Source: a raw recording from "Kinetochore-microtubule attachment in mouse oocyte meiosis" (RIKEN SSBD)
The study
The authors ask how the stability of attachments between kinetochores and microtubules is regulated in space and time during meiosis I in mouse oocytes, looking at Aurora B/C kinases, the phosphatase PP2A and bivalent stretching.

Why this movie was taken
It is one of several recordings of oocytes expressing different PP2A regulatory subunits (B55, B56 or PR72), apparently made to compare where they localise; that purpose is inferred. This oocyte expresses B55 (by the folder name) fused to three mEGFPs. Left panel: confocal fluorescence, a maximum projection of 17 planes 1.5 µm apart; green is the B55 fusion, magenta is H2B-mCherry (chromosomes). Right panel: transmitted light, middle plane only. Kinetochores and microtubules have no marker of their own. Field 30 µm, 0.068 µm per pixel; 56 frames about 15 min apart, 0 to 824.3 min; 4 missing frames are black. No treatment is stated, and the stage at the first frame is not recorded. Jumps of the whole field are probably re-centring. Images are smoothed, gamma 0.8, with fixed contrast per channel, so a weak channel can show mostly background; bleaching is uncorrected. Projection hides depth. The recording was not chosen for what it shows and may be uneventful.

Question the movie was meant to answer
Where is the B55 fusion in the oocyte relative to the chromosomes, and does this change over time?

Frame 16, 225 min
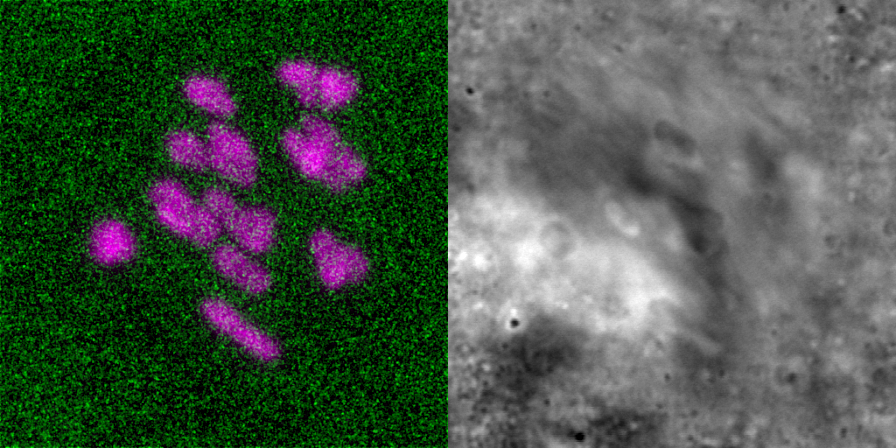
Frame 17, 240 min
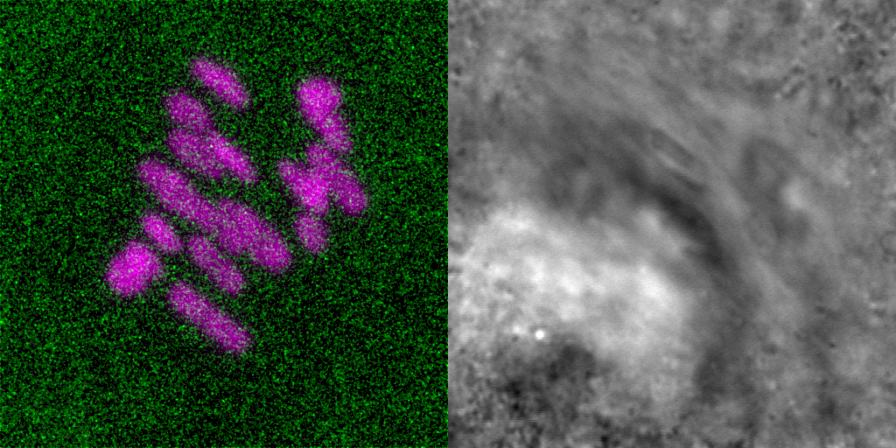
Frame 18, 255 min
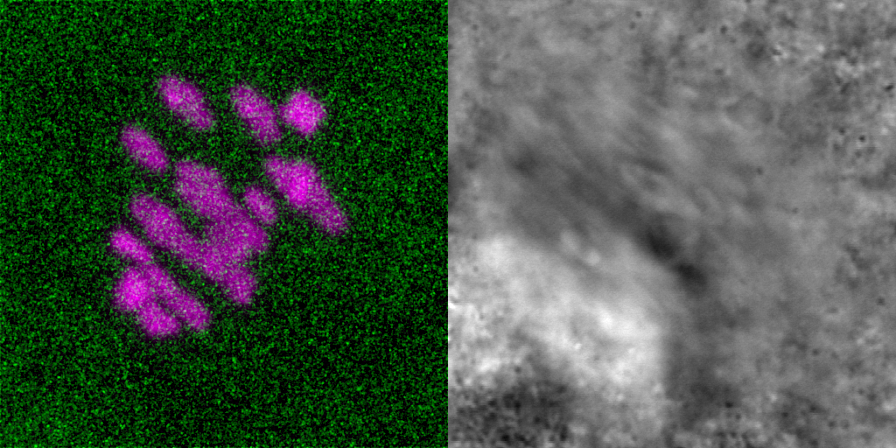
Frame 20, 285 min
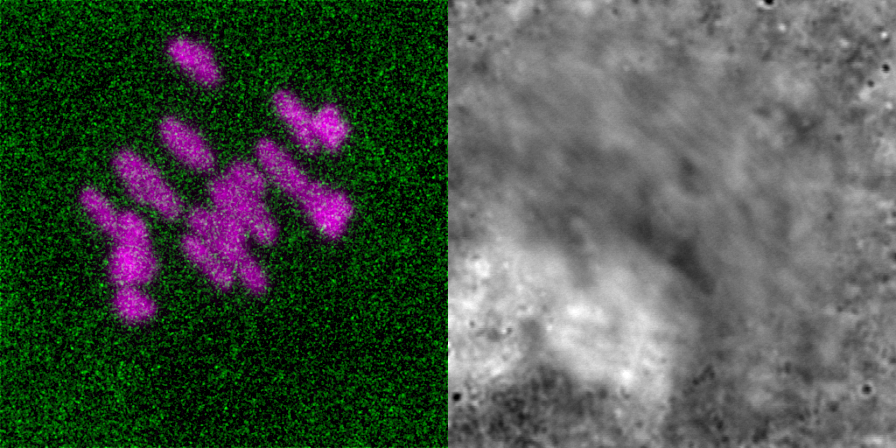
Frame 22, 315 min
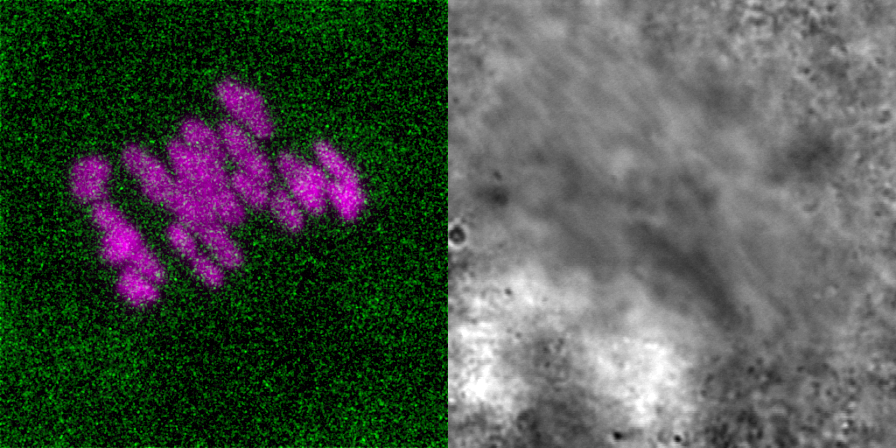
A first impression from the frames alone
Using the droplet as a landmark, the spindle may migrate along its own axis toward the future polar body side. The field is re-centred on the chromosomes, which hides their movement through the oocyte. The refractile mass gives a crude internal reference. It overlaps the chromosomes' flank at 150-225 min, then lies progressively farther toward the later inner pole at 285, 345 and 435 min. By rough estimate the centre-to-centre distance grows from about 8 to 17 µm, and the relative displacement is near 15 µm. The change runs roughly along the diagonal on which the homologues later separate, with the chromosomes moving toward the side of the outer set. It becomes clear only once bivalents share an axis, as expected if migration follows bipolarity. In mouse oocytes actin-dependent migration along the spindle axis is established. That it happens here is inference, because the droplet could itself move and is seen in one plane.

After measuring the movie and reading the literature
One egg's chromosomes slide past a droplet
In one maturing mouse egg, the chromosomes and a large droplet slide roughly 9 to 17 micrometres past each other along the line on which the chromosomes later separate, as expected if the spindle moves toward the cell edge, but which of the two moved was not measured and the pattern was not clearly seen in five other movies.

What the claim needs comes first, because much of it could not be tested. To say that the spindle migrated, one needs its position in the cell. The cortex is out of view until 495 min, stage coordinates are lost, and granules cannot be followed at 15-min intervals. Only movement relative to a droplet is measurable, in 1 oocyte, and 0 of 5 other movies show it clearly.

In that oocyte the relative movement is real. The bivalents share an axis, upper left to lower right, that keeps its direction from 210 to 480 min. Between 225 and 435 min the bright mass moves along this axis toward the later inner pole, while its sideways offset stays near 10 um. The size depends on method: 14.3 um between single frames, 11.7 um between three-frame means, 16.7 um by crop matching, and 8.7 um by a cruder largest-blob measure that suffers from the mass breaking up and leaving the field. The direction is stable for any plausible axis angle. The reader's axial shift near 15 um is within this range; the centre distance growing from 8 to 17 um is not, since I find about 11 to 15. The mass slides past the spindle's flank. Movement starts near 175 min, as the axis forms or slightly before.

Spindle migration is the likeliest main cause, about 65%. The outer chromosome set ends under the cortex on the predicted side. Green cytoplasmic signal thins ahead of the chromosomes and granular cytoplasm gathers behind. These are suggestive only: green also dips just behind the chromosomes, and the dark corner is not at outside level and is mostly clipped to zero. The droplet may have moved too. Injected oil droplets in meiosis I are centred at 0.024 um/min, which would supply about 5 um here. That this mass is such a droplet is inference. Projection and defocus change the size of the shift but are unlikely to create it.

The other movies mostly speak against a general pattern. In L11 the axial position is flat once the axis is steady; in L12 droplet and chromosomes approach each other; PR72 L5 and L20 show no usable trend. In L16 the visible cortex comes nearer across the bivalent axis, although one side only is in view.

Axial migration to the closest cortex is established in mouse oocytes, and droplets alongside migrating spindles have been measured. The record does not discuss it; the paper was not found. Actin was not tested. This is one more example of a known event.

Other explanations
1) The droplet makes most of the movement (centring, or pushed by the spindle): about 25%; some share is likely. Oil droplets are centred in meiosis I at a mean 0.024 um/min, about 5 um in 210 min (inference), that is a third to a half of the shift. In L12 droplet and chromosomes approach each other, so droplets need not simply be left behind. It does not by itself explain the green and texture asymmetry, which is weak.
2) Projection and optics (out-of-focus mass seen in one plane, chromosomes projected over 17 planes; depth change, mass breaking up, frame cut-off): about 7% as the whole cause; they do alter the size (8.7-16.7 um by method).
3) Whole-oocyte rotation: about 2%, since the axis keeps its angle; tilt in depth is not tested.
4) Re-centring or drift: excluded for the relative position, since both panels share the field and chromatin is subtracted.
5) Symmetric spindle elongation alone: about 1%; only by pushing the droplet, which is rival 1.

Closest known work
PMC8077531 (passages opened), nearest: states that the mouse meiosis I spindle 'migrates in a straight manner to the closest cortex along its long axis', citing Verlhac et al. 2000. Same phenomenon; here only motion relative to a droplet, no spindle label or inhibitor.
PMC7054987 (passages opened): oil droplets in meiosis I oocytes are centred (11 of 12; 0.024 um/min; no movement with cytochalasin D) while the spindle moves off-centre. Same pairing; it measures droplets in the oocyte frame, here only the relative motion.
PMC6959240 (passages opened): chromosome tracking of FMN2-dependent migration; no droplet in the passages read.
PMC6168559 (passages opened): pre- and post-anaphase migration; no droplet in the passages read.
Left as new: nothing beyond one more example.

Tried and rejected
Granule tracking: no usable signal. Hard-threshold mass segmentation: breaks up late. Largest-blob method applied alike to 4 movies: 8.7 um in the main movie, no steady same-direction drift in the other 3. Green as a cell-edge marker in the main movie: suggestive only. L20 circle fit: most of the circle is out of field, radius and centre trade off. Claim of a weak repeat in L11: withdrawn.

